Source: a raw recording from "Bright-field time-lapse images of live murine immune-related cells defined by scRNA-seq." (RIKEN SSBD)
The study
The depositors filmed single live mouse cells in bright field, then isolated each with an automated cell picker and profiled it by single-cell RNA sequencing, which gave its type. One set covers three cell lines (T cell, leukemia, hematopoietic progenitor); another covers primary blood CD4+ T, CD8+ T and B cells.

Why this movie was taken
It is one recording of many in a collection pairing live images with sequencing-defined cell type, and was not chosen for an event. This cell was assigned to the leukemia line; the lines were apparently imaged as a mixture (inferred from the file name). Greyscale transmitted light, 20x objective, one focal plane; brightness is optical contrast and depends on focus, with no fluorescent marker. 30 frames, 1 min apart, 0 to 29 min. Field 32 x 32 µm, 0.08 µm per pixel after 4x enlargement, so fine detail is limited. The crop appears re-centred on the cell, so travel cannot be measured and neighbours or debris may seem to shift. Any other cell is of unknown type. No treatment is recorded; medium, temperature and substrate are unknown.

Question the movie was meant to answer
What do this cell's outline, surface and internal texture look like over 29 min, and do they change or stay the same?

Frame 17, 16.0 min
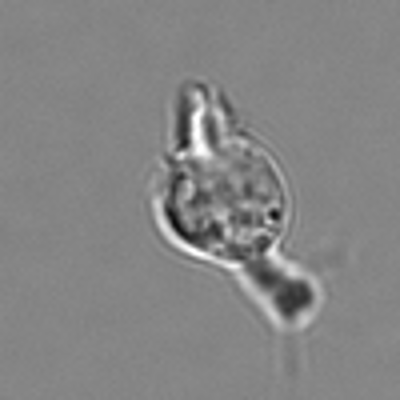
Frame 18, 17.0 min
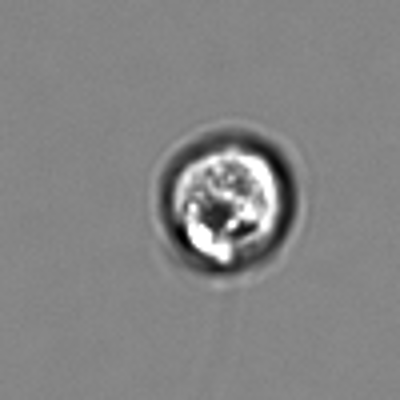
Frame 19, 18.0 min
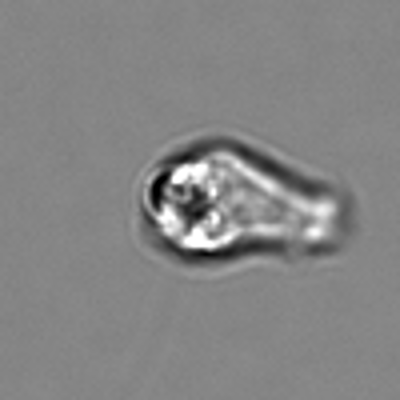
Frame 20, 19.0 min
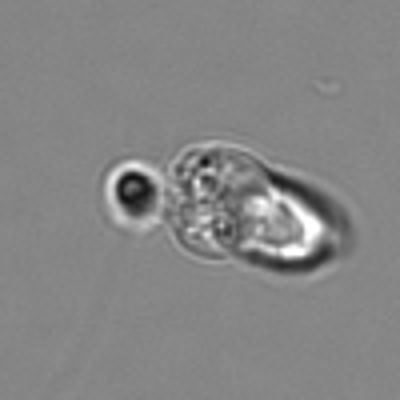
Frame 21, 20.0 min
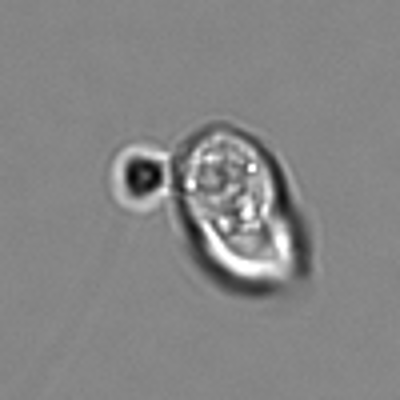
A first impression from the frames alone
The cell reverses by carrying its body over its own anchored rear without dismantling the rear. The body collapses onto the knob's position at 17 min, extends to another side at 18 min and uncovers the knob at 19 min, with streaks still running from the same region. In the textbook scheme a leukocyte reverses by making a long turn or by converting the rear into a front. Here the rear seems to survive as a pivot, allowing a turn of about 130 degrees in three minutes. The hidden passage is inferred because the knob is not resolved at 17-18 min.

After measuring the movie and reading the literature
Cell body crosses its own tethered tail
Once, in one filmed mouse leukemia cell, the body pulled back onto the small knob trailing behind it and came out on the other side within three minutes, with a knob again at its rear; whether it is the same knob, kept intact, is likely but was not seen directly.

First, what is missing. No marker, depth or faster sampling exists, so whether the rear kept its identity cannot be settled. My attempt to measure fibre continuity failed at 18-21 min (call 39C). And this is one event in one cell; none of five other movies shows a rear knob.

What is seen is nevertheless firmer than the first reader could claim. The crop follows the cell, but a faint fixed background pattern recovers its true position (316 of 318 clear frame pairs agree within half a micrometre); a nearly still cell measured in the same way moves a median 0.13 um per minute.

In these coordinates the cell first travels up and left, trailing a dark knob 2.5-3 um wide with thin fibres. At 16 min the body is 10 um from the knob. At 17 min it is round and centred 0.3 um from where the knob had been. At 18 min it extends to the right; at 19 min it is 9 um away on the other side with a knob at its rear. The axis turned 135 degrees, against at most 48 over three minutes away from the event. Masking the knob does not change the body positions (call 39B).

During the two hidden minutes a compact dark patch lies near the line between the knob's visible positions. It is deeper than any interior patch in the 28 frames where the knob is outside (81 and 78 grey levels against 11-58, call 39A). Against this, those two frames have stronger interior contrast overall, the patch is smaller than the knob, and its place alone could be chance (0.20 and 0.07). The knob probably persists, but this is inferred.

Two phrases need narrowing. "Without dismantling": the stalk disappears and the knob becomes rounder, so part may be rebuilt. "Anchored": the knob moves 3.8 um during the event and had been slipping back before it, so it is tethered. The reversal of travel is also uneven: for five minutes after the turn the cell hardly advances, and most later travel is one 15 um step at 25-26 min, when the knob lets go.

The likeliest account is front withdrawal, recoil onto a tethered uropod-like rear, and a new front on the far side. Active contraction and passive swing cannot be told apart.

The record does not mention it. The nearest opened paper says polarised neutrophils usually make U-turns because the rear resists becoming a front; another shows T-cell tails left attached under a drug. What remains is one measured case of a body crossing its tethered rear, which I did not find described in limited searches.

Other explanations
Probabilities 1, 3 and 4 and the best explanation are exclusive; 2 concerns the driving force and overlaps them.

1. Knob absorbed and a new one built at the same attachment: about 25%. For: stalk lost, no marker, two hidden frames, patch smaller than the knob, fibre not measurable at 18-21 min. Against: dark patch in both hidden frames deeper than in 28 controls; a full-size knob by 19 min.

2. Passive swing of a detached cell by flow or plate motion: about 25% for the recoil step. For: change of height or focus at 17-18 min, fast steps, little travel at 19-24 min. Against: a protrusion is already formed at 18 min; no flow record.

3. A different object at 19 min: about 6%. For: darker and rounder. Against: size, position, and being carried with the cell to the end.

4. Ordinary fast U-turn, crop artefact or cell swap: about 4%. Against: the round stage centred on the knob site, loop-consistent registration, projected area 124-185 um2 throughout.

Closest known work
Nearest: PMC8595366 (opened, passages), HL60 neutrophils. Polarised neutrophils often steer the original front in a U-turn instead of repolarising; in channels, reversal turns the rear into a front. Same: a rear that resists conversion. Left as new: the body withdrawing onto a tethered rear and leaving on the other side, in one cell.

PMC2808253 (opened, passages): T cells. A stable uropod can set the migration axis; nocodazole gives frequent turning with loss of a stable uropod; ROCK inhibition gives a tail that stays attached while the body moves on. Same: attached tail. Differs: turning goes with uropod loss, attached tail is drug-induced.

PMC10651737 (opened, passages): review; detached uropod as passive wind vane, rear-adhered cells under flow. Differs: flow.

PMC9630475 and PMC3808352 (opened, passages): failed uropod retraction gives elongated neutrophils. Differs: no reversal in the passages read.

PMC10431918, PMC13694715: seen in search results only, not opened; uropod detachment in extravasation.

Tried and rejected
Gain-6 display saturated; replaced by contrast-stretched frames. Pairwise registration limited to 45 px was weak for frames 17 to 18 and at its search edge for 26 to 27; replaced by the all-pairs solution.

Could processing have produced it? The 4x enlargement, fixed contrast and crop cannot move the body across the knob: registration is loop-consistent and no frames were averaged or dropped according to the record. One-minute sampling could hide a knob rebuild or a fast path around. Whether the pattern belongs to the camera or the dish was not established; if the camera, stage error adds up to about 0.45 um per step (plate9_90), far below the 6-10 um body steps but not measured on this plate.

Fibre tracking by row minimum (call 39C) was inconclusive. The wind-vane search returned nothing relevant.

